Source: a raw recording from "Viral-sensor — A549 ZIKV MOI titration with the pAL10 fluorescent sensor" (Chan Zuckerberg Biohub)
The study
A viral-sensor timelapse collection of live A549 human lung adenocarcinoma cells carrying a fluorescent Zika-virus sensor, with an uninfected well and wells given Zika virus at MOI 0.2, 1 or 5, 16 fields each.

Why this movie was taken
It is one field of the MOI 1 well (05), not chosen for what it shows. Left: confocal fluorescence, white = pAL10. From general knowledge, not the record, such flavivirus sensors are anchored in the endoplasmic reticulum and are designed to move to the nucleus when cut by the viral protease. Right: label-free phase of the same field, one plane. 100 frames, 30 min apart, 0 to 49.5 h after the first frame; time since infection is not recorded. 0.412 µm per pixel. Fluorescence is a projection that may not span the whole cell depth, shown with gamma 0.7 and fixed contrast; the brightest parts can saturate. Bleaching, drift and focus are uncorrected. Fields of one well can overlap and are not independent replicates.

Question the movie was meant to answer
Does the sensor's distribution or brightness change over time in cells given Zika virus at MOI 1, in which cells and when, and does cell appearance in phase change?

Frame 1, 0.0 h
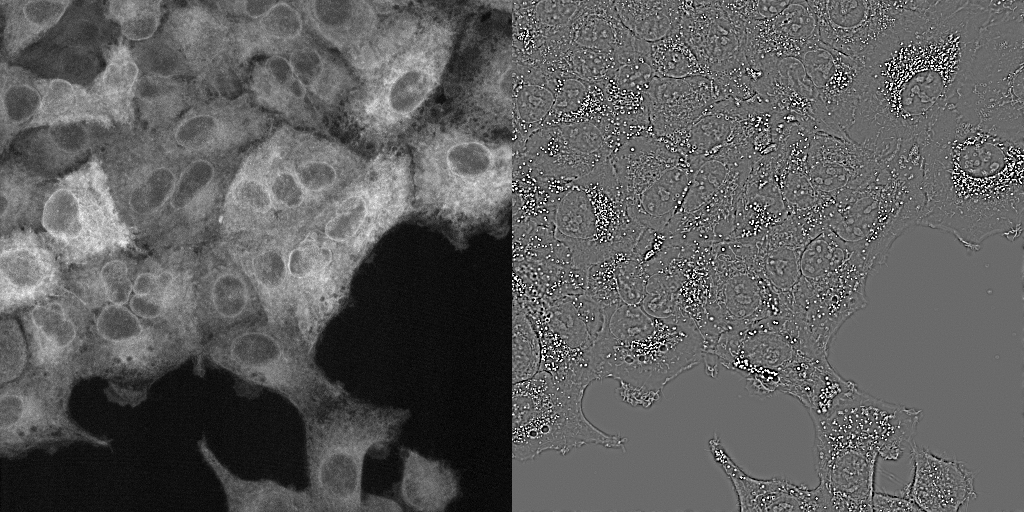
These A549 cells, an epithelial line from human lung adenocarcinoma, have been given Zika virus, which builds its replication machinery on the endoplasmic reticulum (ER). From other work, the viral genome is translated there into a polyprotein that host proteases and viral NS2B-NS3 cut apart. The pAL10 sensor probably sits in that same membrane as a decoy substrate, so protease activity should release its fluorescent part into the nucleus. The experiment therefore asks which cells move signal from ER to nucleus, and whether damage follows.

Most cells now look uncut: pAL10 fills a fine cytoplasmic meshwork and outlines the nuclear envelope, which is continuous with the ER, while nuclear interiors stay darker. One lobed nucleus near the sheet's free edge, and one in a bright cell at the left border, are nearly as bright as their cytoplasm. That could be early cleavage, but ER lying over or under the nucleus in the projection would look the same. Overall brightness differs several-fold between cells, probably from uneven sensor expression, so the nucleus-to-cytoplasm contrast within each cell is the better readout.

The cells look healthy, spread and attached in a sheet with open gaps, some extending thin protrusions into them. Phase shows nucleoli and refractile perinuclear granules, probably lipid droplets or lysosome-related vesicles, with no widespread rounding.

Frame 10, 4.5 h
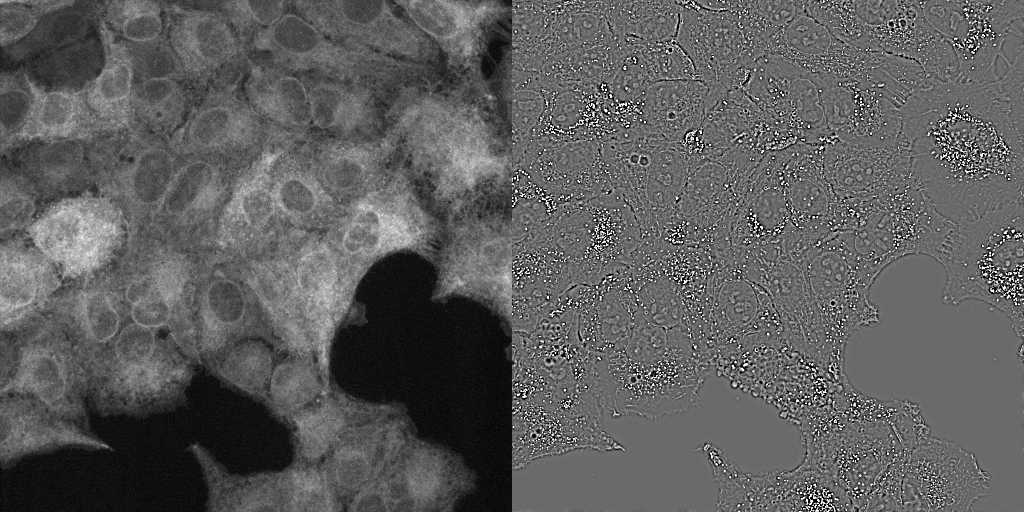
The cells are behaving like a growing, motile epithelium, and none shows a convincing ER-to-nucleus switch of pAL10. Two divisions stand out around the bridge of cells between the gaps. The lower cell draws in on retraction fibres around a dark band at 1.0 h, probably condensed chromosomes excluding ER, and by 1.5 h is two bodies joined by a thin neck, which respread over the next two hours. Above it, another cell rounds up by 4.0 h and is replaced at 4.5 h by two adjacent bodies with a blebby surface, best read as mitosis followed by early respreading. Meanwhile the sheet advances into the gaps, probably by actin-driven protrusion.

Two strongly expressing cells, one beyond the free edge and one near the left border, lose their dark nuclear outline between about 2 and 4.5 h. Cleavage could do this, but the signal stays mesh-like instead of filling a sharp nucleus. In the first cell, granules also move from beside the nucleus to over it, so ER and organelles overlying the nucleus, or a focus change, are more likely. The pale lobed nucleus noted earlier has not brightened relative to its cytoplasm, which weakens early cleavage there.

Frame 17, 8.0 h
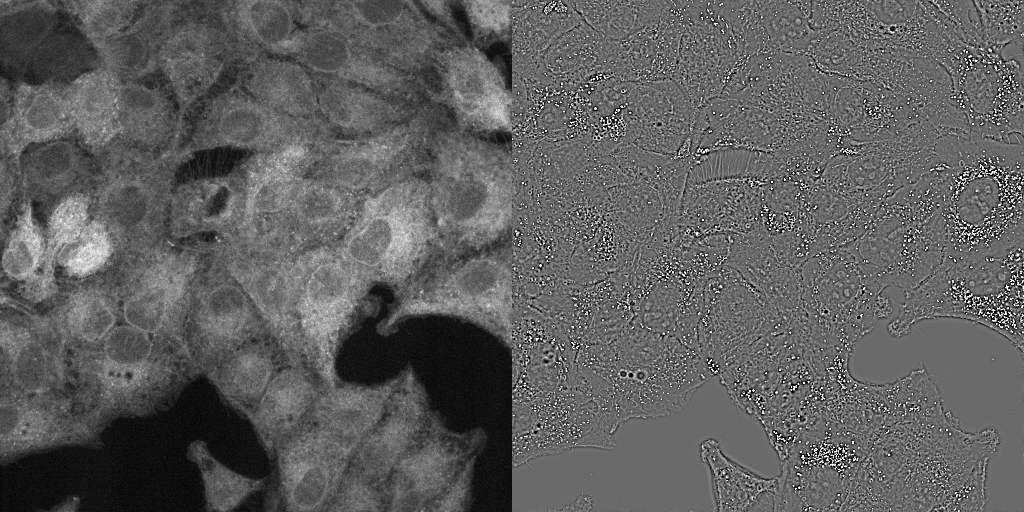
The sheet is still dividing and closing gaps, and pAL10 gives no clear sign of protease cutting. The bright cell near the left border narrows by 6.0 h and is replaced by 7.0 h with two small, rounded, adjacent bodies that begin to respread by 8.0 h, best read as division. Its bright neighbour contracts on retraction fibres around a dark core at 6.5 h, rounds and then puts out processes; this is probably mitosis too, but it sits at the field edge and a second daughter isn't clearly seen. Their extra brightness probably reflects thicker, compact cell bodies, not new sensor.

The strongly expressing cell beyond the old free edge regains a dark nucleus by 7.0–8.0 h, as its granules return to a perinuclear ring. This supports overlying ER or focus over cleavage, since sensor released into the nucleus should not leave so readily. The lobed nucleus also rounds up and stays darker than its cytoplasm.

A cell facing the right-hand gap extends a thin arm toward the sheet, narrowing it. Mid-sheet, a cell pulls back between 7.5 and 8.0 h around a dark central bar, leaving parallel retraction fibres still anchored to its neighbour or the substrate. The bar fits condensed chromosomes excluding ER, so this is probably another mitosis.

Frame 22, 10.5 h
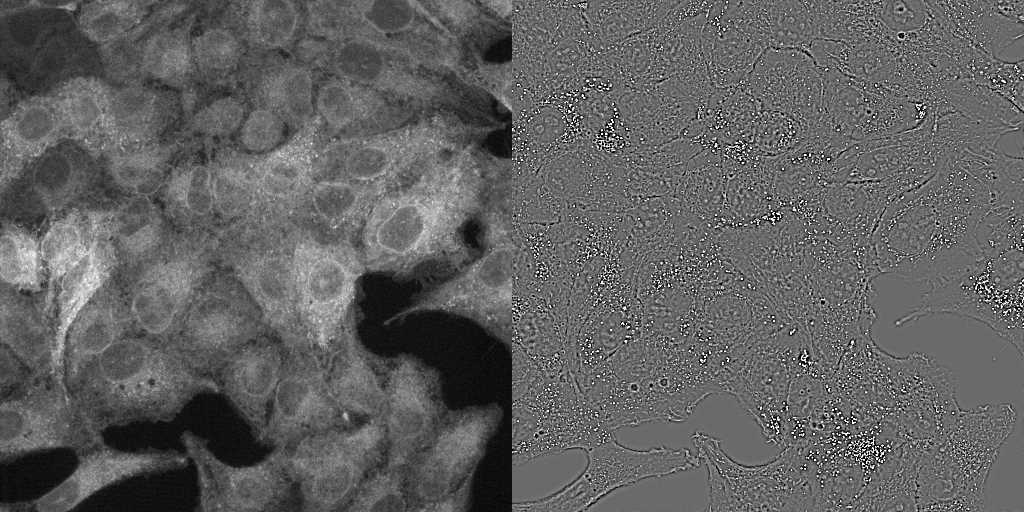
The sheet is still proliferating, and its ER still holds pAL10 largely outside the nuclei. The mid-sheet cell with the dark bar at 8.0 h has probably completed its division, since narrow, adjacent bodies occupy its place by 9.0 h. To its left, a second cell shows the same bar and retraction fibres at 9.0 h, then becomes two bodies by 9.5 h. Above them, another cell is round in phase at 9.5 h, a pair at 10.0 h and two small, respreading bodies at 10.5 h. Retraction fibres probably keep such cells anchored and guide respreading.

The strongest expressers near the right gap keep bright nuclear rims around darker interiors, arguing against extensive cleavage. Their cytoplasmic puncta are of unknown identity and don't by themselves indicate infection.

Bright cells at the left border elongate into a long tail. In the lower gap, a newly extended arm reaches the opposing cell by 10.5 h, while thin lamellae narrow the right gap.

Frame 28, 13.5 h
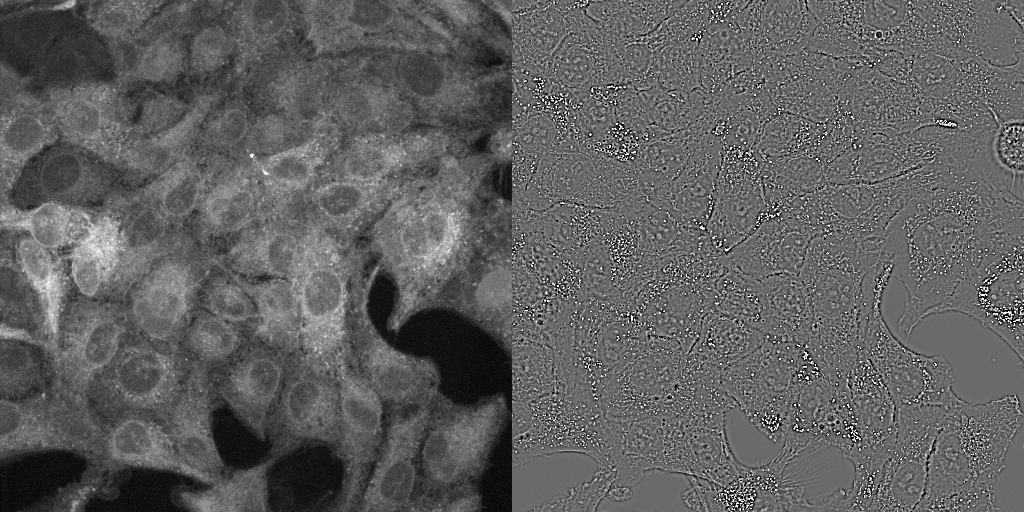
One cell at the right border is now the first good candidate for viral protease cutting: by 13.0–13.5 h its nucleus is a smooth oval brighter than the surrounding cytoplasm, inside the perinuclear granules seen in phase. At 10.5 h that contrast was absent. Released sensor accumulating in the nucleus would look like this, unlike the mesh-like signal in earlier suspects, but the cell is cut off by the field edge, so the call needs its persistence.

The strong expresser beside it also loses its crisp dark nucleus after 12.0 h, but grainy, punctate signal makes overlying ER the likelier cause. Most other nuclei, including those of the bright left-hand cells, remain darker than their cytoplasm.

Division continues. A mid-sheet cell draws in around a dark core at 11.5 h, opening a transient gap that closes by 13.5 h, probably another mitosis. Close by, a second cell rounds at 12.5 h, becomes two small bodies by 13.0 h and respreads by 13.5 h. Another cell rounds higher up at 12.5–13.0 h; a third is round at the right border, anchored by retraction fibres, its fate open.

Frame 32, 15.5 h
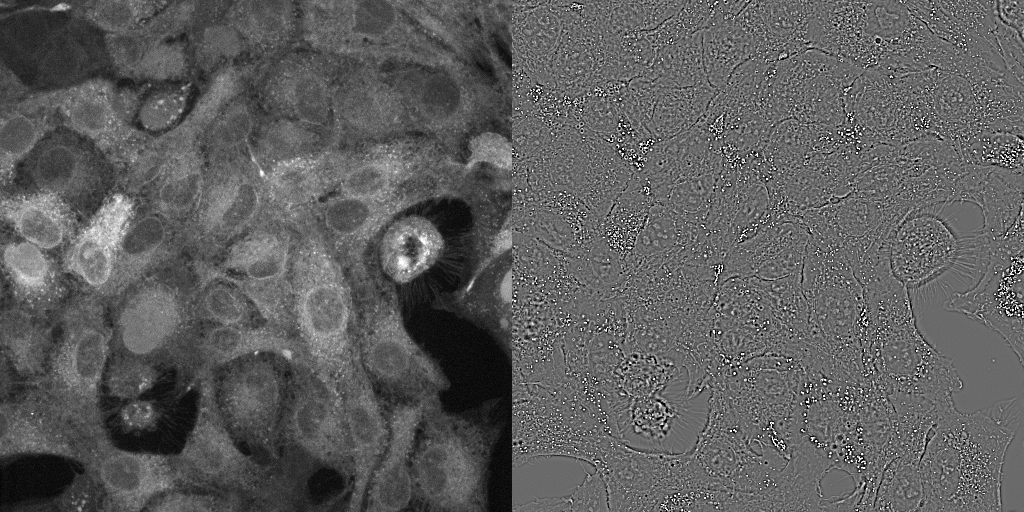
Viral protease cutting now looks likely in several scattered cells, while division continues nearby. The right-border candidate has kept a smooth nucleus brighter than its cytoplasm since 13.0 h, even as its edge retracts at 15.5 h, which strengthens the case for released pAL10 accumulating there. A large mid-left nucleus gradually loses its rim-like pattern and by 15.0–15.5 h is a uniform bright oval. Near the top, one nucleus switches from darker than its cytoplasm at 14.0 h to smooth and clearly brighter by 14.5–15.0 h, and its neighbour and a small puncta-rich cell below seem to be following. In a strong expresser near the left border, the nucleus brightens past its cytoplasm only at 15.5 h, so that call is provisional; its neighbours keep darker, rimmed nuclei.

The strong expresser beside the right gap shows folded membranes crossing its nuclear region at 15.0 h, then rounds on retraction fibres, with pAL10-rich ER ringing a dark core, probably condensed chromosomes. This fits nuclear envelope breakdown, not cleavage. A lower-left cell follows the same course, becoming two blebby bodies by 15.5 h, probably daughters, though death isn't excluded. The round right-border cell became two at 14.0 h, resolving its fate as division.

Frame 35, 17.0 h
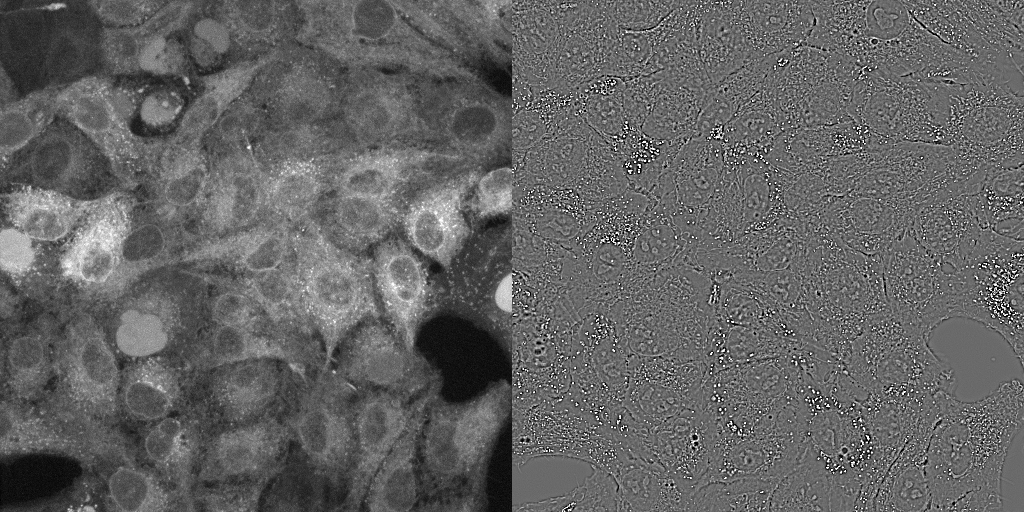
Viral protease cutting of pAL10 now looks established in several scattered cells, while their neighbours keep it on the ER. The right-border candidate has a very bright, smooth nucleus inside dim, punctate cytoplasm, as expected if the fluorescent fragment has left the membrane. The left-border call is no longer provisional: its nucleus stays far brighter than its cytoplasm. The mid-left nucleus keeps brightening and becomes lobed by 16.5–17.0 h. The two cells near the top and the small puncta-rich cell below them brighten too, and by 17.0 h their nuclei are notched around a rounded, grainy zone of cytoplasm. In other Zika-infected A549 cells, replication vesicles gather on one side of the nucleus inside a vimentin cage [PMC13288479], so such clusters probably make these dents, though nothing here marks virus. The scatter fits separate, unsynchronised infections, and none of these cells has rounded up or visibly died.

The strong expresser beside the right gap divides by 16.0 h, and its daughters rebuild rimmed, darker nuclei by 17.0 h, confirming mitosis without extensive cleavage. The lower-left blebby pair also respreads with rimmed nuclei, so those were daughters rather than dying cells.

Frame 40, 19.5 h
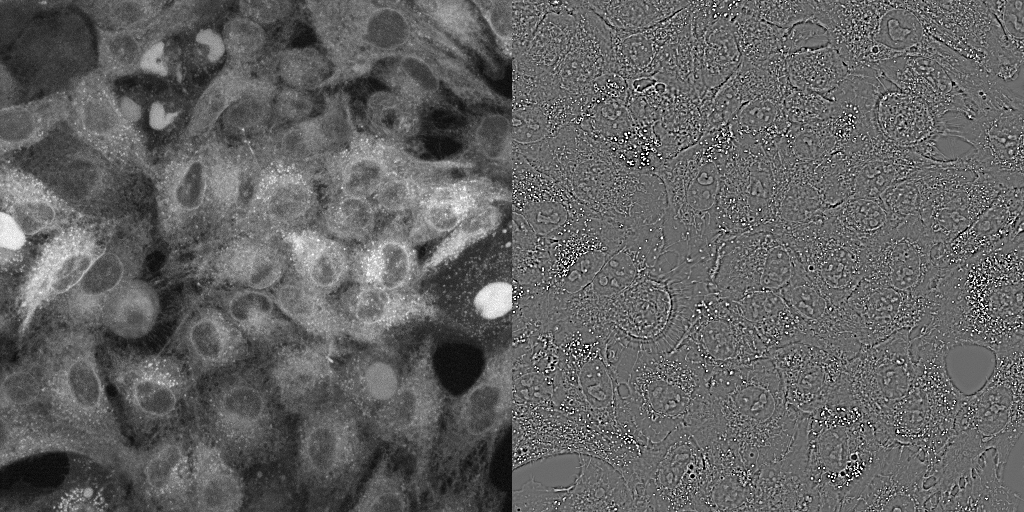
Cleaved pAL10 now behaves like a soluble pool that depends on an intact nuclear envelope. The mid-left cell keeps its bright, lobed nucleus through 18.5 h, then loses it by 19.0 h as signal spreads through the cell; by 19.5 h the cell is round and anchored by retraction fibres. This best fits a cell entering mitosis despite protease activity, with envelope breakdown releasing the fragment, though early death isn't excluded.

The notches in the top cells' bright nuclei deepen into kidney shapes and crescents around their grainy juxtanuclear zones, as expected if one-sided clusters of replication membranes are growing there; no viral marker confirms it. The left- and right-border nuclei stay bright. Two more cells join: a small neighbour of the puncta-rich cell, with a smooth nucleus by 18.0 h, and a cell above the shrinking right gap, whose smooth nucleus clearly exceeds its cytoplasm from about 18.0 h.

Uncut cells still proliferate: the central puncta-rich cell loses its nuclear outline at 17.5 h, is two rounded bodies at 18.0 h, and has daughters with rimmed, darker nuclei by 19.5 h.

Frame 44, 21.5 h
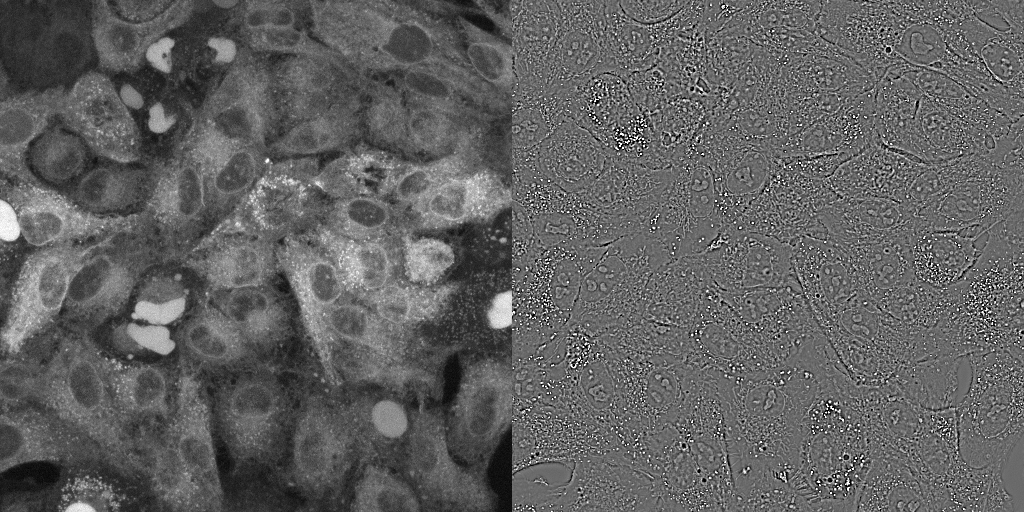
Cutting of pAL10 hasn't stopped this infected cell from dividing: the round mid-left cell was in mitosis, not dying. It separates into two bodies by 20.0 h, and by 20.5 h each holds a bright nucleus. These brighten further and become irregular by 21.5 h while their cytoplasm dims, so the rebuilt envelopes probably reimport the released fragment, concentrating it in small nuclei, with continued cutting possibly adding more. Both daughters presumably inherit viral replication membranes.

The cleaved nuclei near the top and at both side borders stay bright, and the one beside the narrowing right gap brightens. The puncta-rich cell cut off by the bottom edge now shows a bright nucleus, a provisional new candidate.

Cells with uncut sensor also divide. A dim cell above the left-border group becomes two blebby bodies at 20.5 h, then daughters without bright nuclei. Jagged dark bars in an upper-right cell at 21.5 h probably mark condensed chromosomes. A strong expresser near the right border contracts into a compact body; its fate is open.

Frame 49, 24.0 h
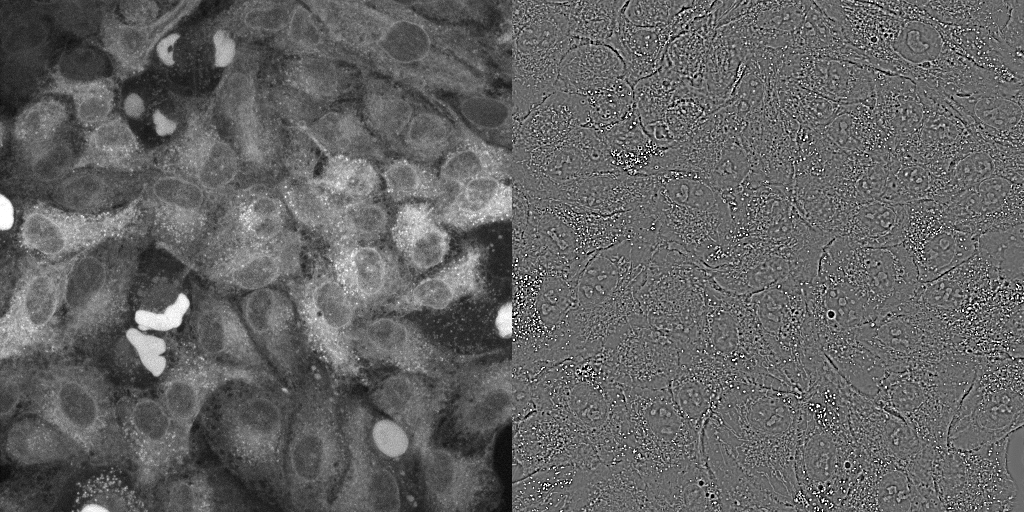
Viral protease cutting stays confined to the cells already identified, while neighbours with largely uncut pAL10 keep dividing around them. The mid-left daughters' bright nuclei become more deeply bent and lobed, with very little signal left in their cytoplasm, probably because replication membranes or cytoskeleton press on them; saturation hides any further brightening. The top nuclei stay notched, those at both borders and near the right gap stay bright, and the bottom-edge nucleus persists, strengthening that call. None of these cells clearly rounds up or dies.

The upper-right cell with dark bars is compact at 22.0 h, its old area crossed by retraction fibres. Nearby, the central puncta-rich cell is replaced by small rounded bodies; rimmed, darker nuclei return in this area by 22.5–23.0 h, best read as two mitoses. An upper-left cell also appears to split at 22.0–22.5 h.

The compact strong expresser respreads as a tapered cell with one rimmed nucleus, so it neither visibly divided nor died. A lower-right cell rounds at 23.0–23.5 h and flattens by 24.0 h, outcome unclear.

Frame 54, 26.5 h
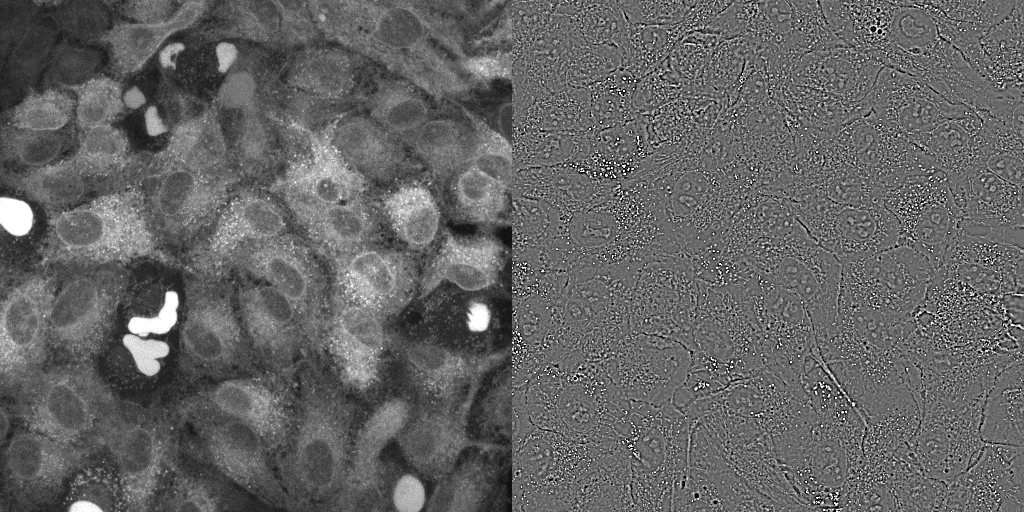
Viral protease cutting of pAL10 probably now extends to one more cell beside the notched top nuclei. Its dim, rimless nucleus becomes a smooth oval brighter than its cytoplasm by 25.0 h and stays so through 26.5 h. This neighbour could have been infected by spread or simply be a slower first-round infection; the movie can't separate them. Above the bright lower-right nucleus, a second smooth, rimless body appears at 24.5 h and lengthens, but it may be a thin cell body rather than a nucleus, so that call is provisional.

The right-border cell moves into view with a very bright, ragged nucleus amid dim cytoplasm with scattered puncta, and coarse, granular phase texture nearby. Nuclear deformation by replication membranes or early injury could explain this, but it has not rounded up.

Strong expressers nearby keep rimmed, darker nuclei, one crossed by a membrane fold, while another retracts its tail. A lower-left cell stretches and crawls rightward; no division is clear in this interval.

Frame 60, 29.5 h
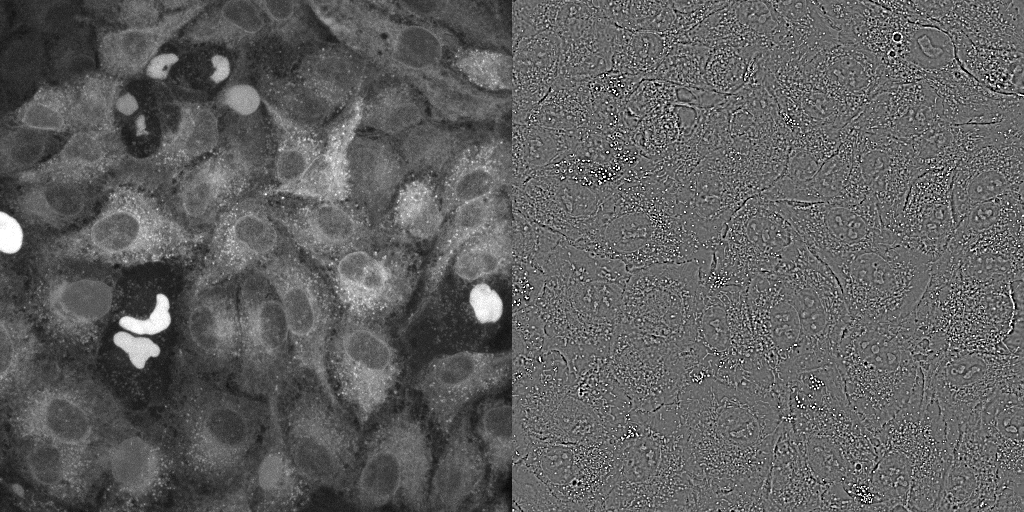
Viral protease cutting of pAL10 is probably reaching more cells. The cell left of the bright-lobed daughters loses its dark, rimmed nucleus and shows a smooth oval at least as bright as its cytoplasm by 29.0–29.5 h. Two cells near the bottom edge gain smooth, brighter nuclei from about 28.0–29.0 h. These calls are provisional; viral spread or slower first-round infection could explain them. The later candidate beside the notched nuclei brightens and rounds, strengthening that call.

The right-border nucleus is split-looking at 27.0–27.5 h but a smooth, larger oval by 29.0 h, so its raggedness was largely reversible deformation, not disintegration. The two notched nuclei at the top persist, but that of the small puncta-rich cell below them shrinks to an irregular remnant from about 27.0 h in a cytoplasm that has lost nearly all its signal, with coarse, vesicle-like phase texture there from about 28.0 h. ER-derived vacuolation, known from other Zika infections [PMC6971992], or early injury could cause this; death isn't shown.

The elongated lower-right body widens into a cell with a darker, rimmed nucleus, so it was a cell body and not a cut nucleus. The bright nucleus below it leaves the field.

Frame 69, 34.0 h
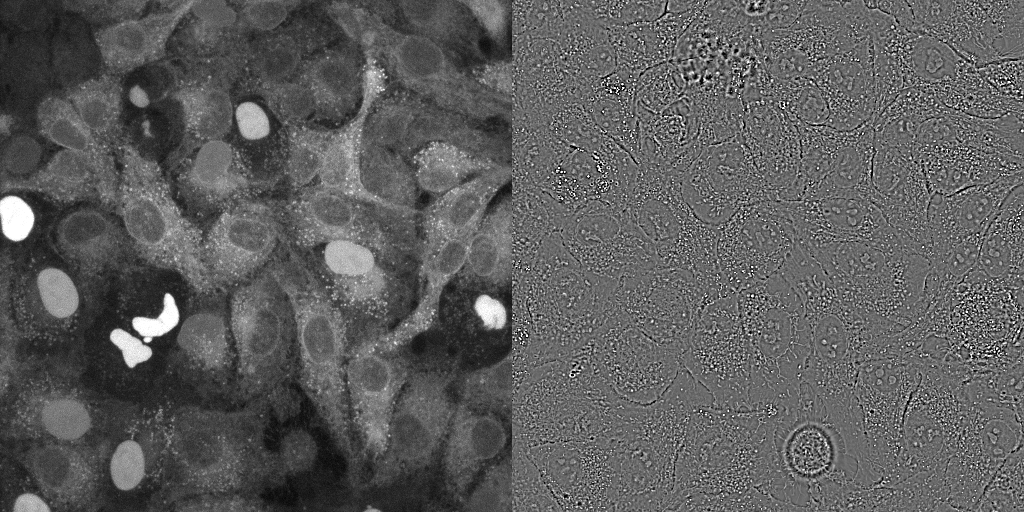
Cutting of pAL10 is accelerating across the sheet, and some early-cut cells now appear to be dying. A strong expresser right of centre still has a rimmed nucleus at 30.0 h, but by 32.0 h it holds a smooth oval brighter than its cytoplasm. Its cytoplasm then dims by 34.0 h, as expected if the ER pool drains into the nucleus over hours. The cell left of the bright-lobed daughters and the later candidate near the notched nuclei brighten clearly, firming up those calls. A lower-left nucleus also turns smooth and bright. Two mid-field nuclei are provisional additions.

Of the two notched top nuclei, one vanishes by 30.0 h; the other breaks into pieces at 32.5 h and is gone by 33.0 h. A coarse, vesicle-filled patch spreads there in phase, so vacuolation followed by nuclear and membrane rupture is likely, though unproven.

The right-border cell retracts with a ragged edge but stays attached. A lower cell whose nucleus had become smooth is round by 34.0 h; mitosis or death remains open.

